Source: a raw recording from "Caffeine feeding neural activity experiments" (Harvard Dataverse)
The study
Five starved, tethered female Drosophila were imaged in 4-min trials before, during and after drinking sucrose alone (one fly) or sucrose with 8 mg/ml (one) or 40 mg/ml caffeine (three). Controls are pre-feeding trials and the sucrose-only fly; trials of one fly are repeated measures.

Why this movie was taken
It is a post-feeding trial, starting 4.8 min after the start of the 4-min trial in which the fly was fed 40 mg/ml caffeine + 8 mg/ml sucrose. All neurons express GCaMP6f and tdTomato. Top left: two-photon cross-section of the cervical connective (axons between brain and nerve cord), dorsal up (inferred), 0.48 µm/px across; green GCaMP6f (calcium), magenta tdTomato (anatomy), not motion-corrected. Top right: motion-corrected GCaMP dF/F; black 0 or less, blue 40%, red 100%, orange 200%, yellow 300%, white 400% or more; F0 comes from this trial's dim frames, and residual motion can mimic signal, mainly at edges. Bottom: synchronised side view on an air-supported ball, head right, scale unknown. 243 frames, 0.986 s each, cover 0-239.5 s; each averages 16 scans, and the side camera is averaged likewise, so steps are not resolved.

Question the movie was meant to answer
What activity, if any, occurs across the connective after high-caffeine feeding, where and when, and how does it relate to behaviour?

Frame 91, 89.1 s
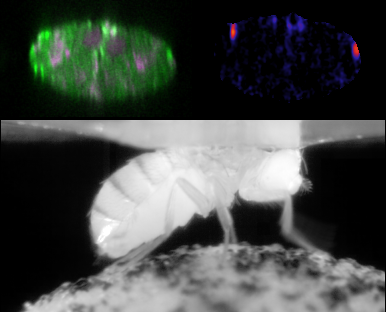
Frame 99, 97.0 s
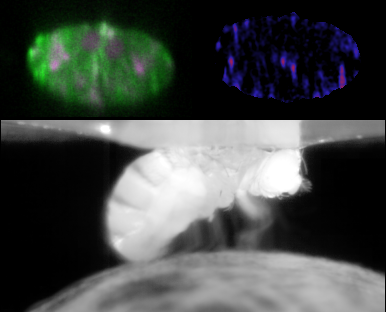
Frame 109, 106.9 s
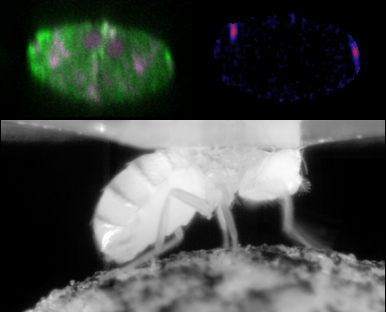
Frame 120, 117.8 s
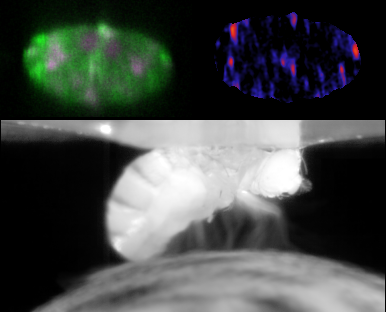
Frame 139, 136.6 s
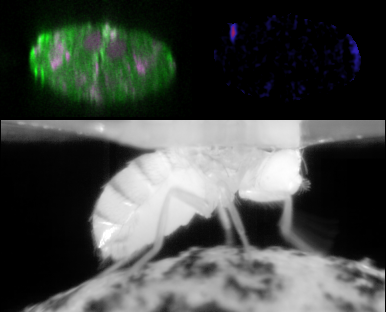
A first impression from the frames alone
The lateral pair often builds just before the fly halts, so it could carry a slowing command. Seen: the pair or its dorsolateral member rises in the closing seconds of several bouts: from about 83 s before the stop at 89 s, at 104.9-105.9 s, at 135.6 s as the fly slows, and at 159.3 s after being quiet through most of a long walk. The notes reject a stop signal because the rise precedes the stop, but a command that causes slowing should precede it. Inference: the axons could carry a brake-like signal, feedback from legs loaded during deceleration, or a signal for the abdomen uncurling that accompanies many of these stops. Against a pure brake, the pair is high at 2-13 s and 38-52 s while movement continues, and builds for four seconds from the onset at 167.3 s.

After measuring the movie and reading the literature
No clear brake signal before the fly stops
Two patches of nerve fibres in a fly's neck brightened before 6 of 12 stops, but their brightness did not improve the prediction of stopping beyond the fly's speed, and after allowing for wider neck activity rises and falls before stops were equally common (4 and 4).

What came out against my own account comes first. The idea that these axon groups trail the rest of the connective holds in this movie only: the pair lags the centre by one frame in 1 of 6 movies and by none in 5. No causal test, real velocity trace or cell identity is available.

Seen: two linked lateral groups (r=0.85) brighten before 6 of 12 stops, dim before 2 and stay flat before 4. The mean rise, 0.13 dF/F, is not clear against shifted stop times or speed-matched moments (p=0.10 for both), although the level before stops is higher than matched (p=0.02) and the dorsolateral group alone is stronger (p=0.004). Peaks fall near stops more than by chance, 10 of 20 against 4.8 expected, and 7 of 17 steep rises are followed by a stop against 3.3 expected (p=0.02). So the timing relation is real but loose: half the peaks have no nearby stop.

The command reading needs the pair to predict stopping beyond speed. With the blur proxy it does not (p=0.58). It also needs an excess over general activity. After a filtered central and background signal is removed, stops split 4 up, 4 down, 4 flat (p=0.26). This supports shared movement activity, but not cleanly. The centre does not rise significantly before stops in this fly; an unfiltered regression leaves a pre-stop term (p=0.02), halved when abdomen posture and foreleg haze are added (p=0.16); and residual rises persist at stops 91, 163 and 176. Posture at the halt is therefore a serious rival.

In four testable movies from three other flies, lateral groups rise before stops in 3 of 4 (44 stops, p=0.036), including sucrose only. The centre rises as much, and the corrected excess is not significant at five moving frames (p=0.32); a seven-frame version including this fly is (p=0.028, one of nine variants). Nothing here points to caffeine.

Could processing produce it? Each frame averages a second, so a one-frame lead over a stop is not trustworthy, but a 4-5 frame rise is beyond that. Tissue motion contributes to the background. tdTomato rises at the spots too, less than green and consistent with bleed-through, which I infer.

Nearest known work: Brake ascending neurons ramp before grooming halts (PMC11446846), and descending axons encoding rest lie at the lateral extremities (PMC9605690). What is left as new is the timing of one pair in one trial. The brake reading is not supported here, though not excluded; command, feedback and posture remain untested.

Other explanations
(a) Posture or action at the halt (abdomen uncurling, foreleg lifting, ball pushing), about 25%. For: pair 0.21 four frames before uncurling, 0.70 at it, n=7; forelegs sweep at several halts; adding these regressors cuts the pre-stop term from 0.13 to 0.07, p=0.16. Against: with posture and foreleg haze alone, the rise is still 0.11 with 6 of 12 stops up (p=0.13); foreleg sweeping at frames 189-193 and 213-216 (haze) has little pair activity. Not separable here.

(b) A brake or slowing command, or leg-load feedback, about 10%. For: pair near zero then rising in the last 4-5 frames of two 22-frame bouts (stops 138, 163); the favourable counts in observation_details. Against: no predictive gain over speed; 10 of 20 peaks without a stop; strong activity in continued walking; centre rises equally in the other flies. Command and feedback cannot be told apart from timing at 1 s.

(c) Motion, focus or averaging as the main cause, about 10%. For: background dF/F correlates with DL and LE (0.71, 0.61); tdTomato also rises at the spots (16.4 to 23.5; 14.2 to 19.2) and tracks green (r about 0.8). Against: green rises more (83 to 182; 48 to 112); red-on-green slope 0.07-0.08 fits bleed-through (inferred, not measured separately); spots remain in sharp frames after stops.

Processing: the movie is one section, not a projection over depth, but each frame averages 16 scans (1 s), so order within a second is lost and a mixed walking/still frame can look like a rise before a stop. dF/F below zero is clipped, so 'silent' means at floor. This could produce a one-frame lead but not a 3-5 frame rise. The first reader chose examples; the all-stop count corrects that.

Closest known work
Nearest: PMC11446846 (opened). Six Brake ascending neurons are active in a subset of halts, with ball pushing or grooming, and ramp before grooming together with a dip in velocity. Same: calcium rising before some halts. Different: identified cells with activation and silencing; here unidentified axon groups.

PMC9605690 (opened): descending axons in the same cross-section; walking axons across the dorsal connective, rest-encoding axons medially and at the lateral extremities. Same location and method; here the pair is lower at rest.

PMC10076225 (opened): most ascending neurons encode walking or rest, some foreleg actions. Same kind of behavioural-state signal; no pre-halt ramp in passages read.

PMC9411199 (source, opened). PMC12778575 and PMC10168698 seen in search only, not opened.

Left as new: only the description of this pair's timing in one trial of one fly.

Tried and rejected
A pure foreleg code; a regular oscillation (autocorrelation shows no clear second peak); turning from ball-blur orientation (r=-0.10, unsigned and crude); green saturation (0.05% of values). The first stop-alignment script gave no output and was rerun. Matching that allowed 3-frame bouts was contaminated by bout onset (raw p=0.019 pooled over 73 stops, including this fly) and was tightened. A check holds nine signal-by-window variants and no p-value in this report is corrected for multiple tests. Sensitivity check: the same alignment detects a different pattern in the midline group, which is lower before stops than at speed-matched moments (0.22 vs 0.62, none of 500 draws lower). Failed replication: the one-frame lag behind the centre, 1 of 6 movies. Not run: regression on real ball velocity, 16 Hz timing, pre-feeding trials, silencing or activation.

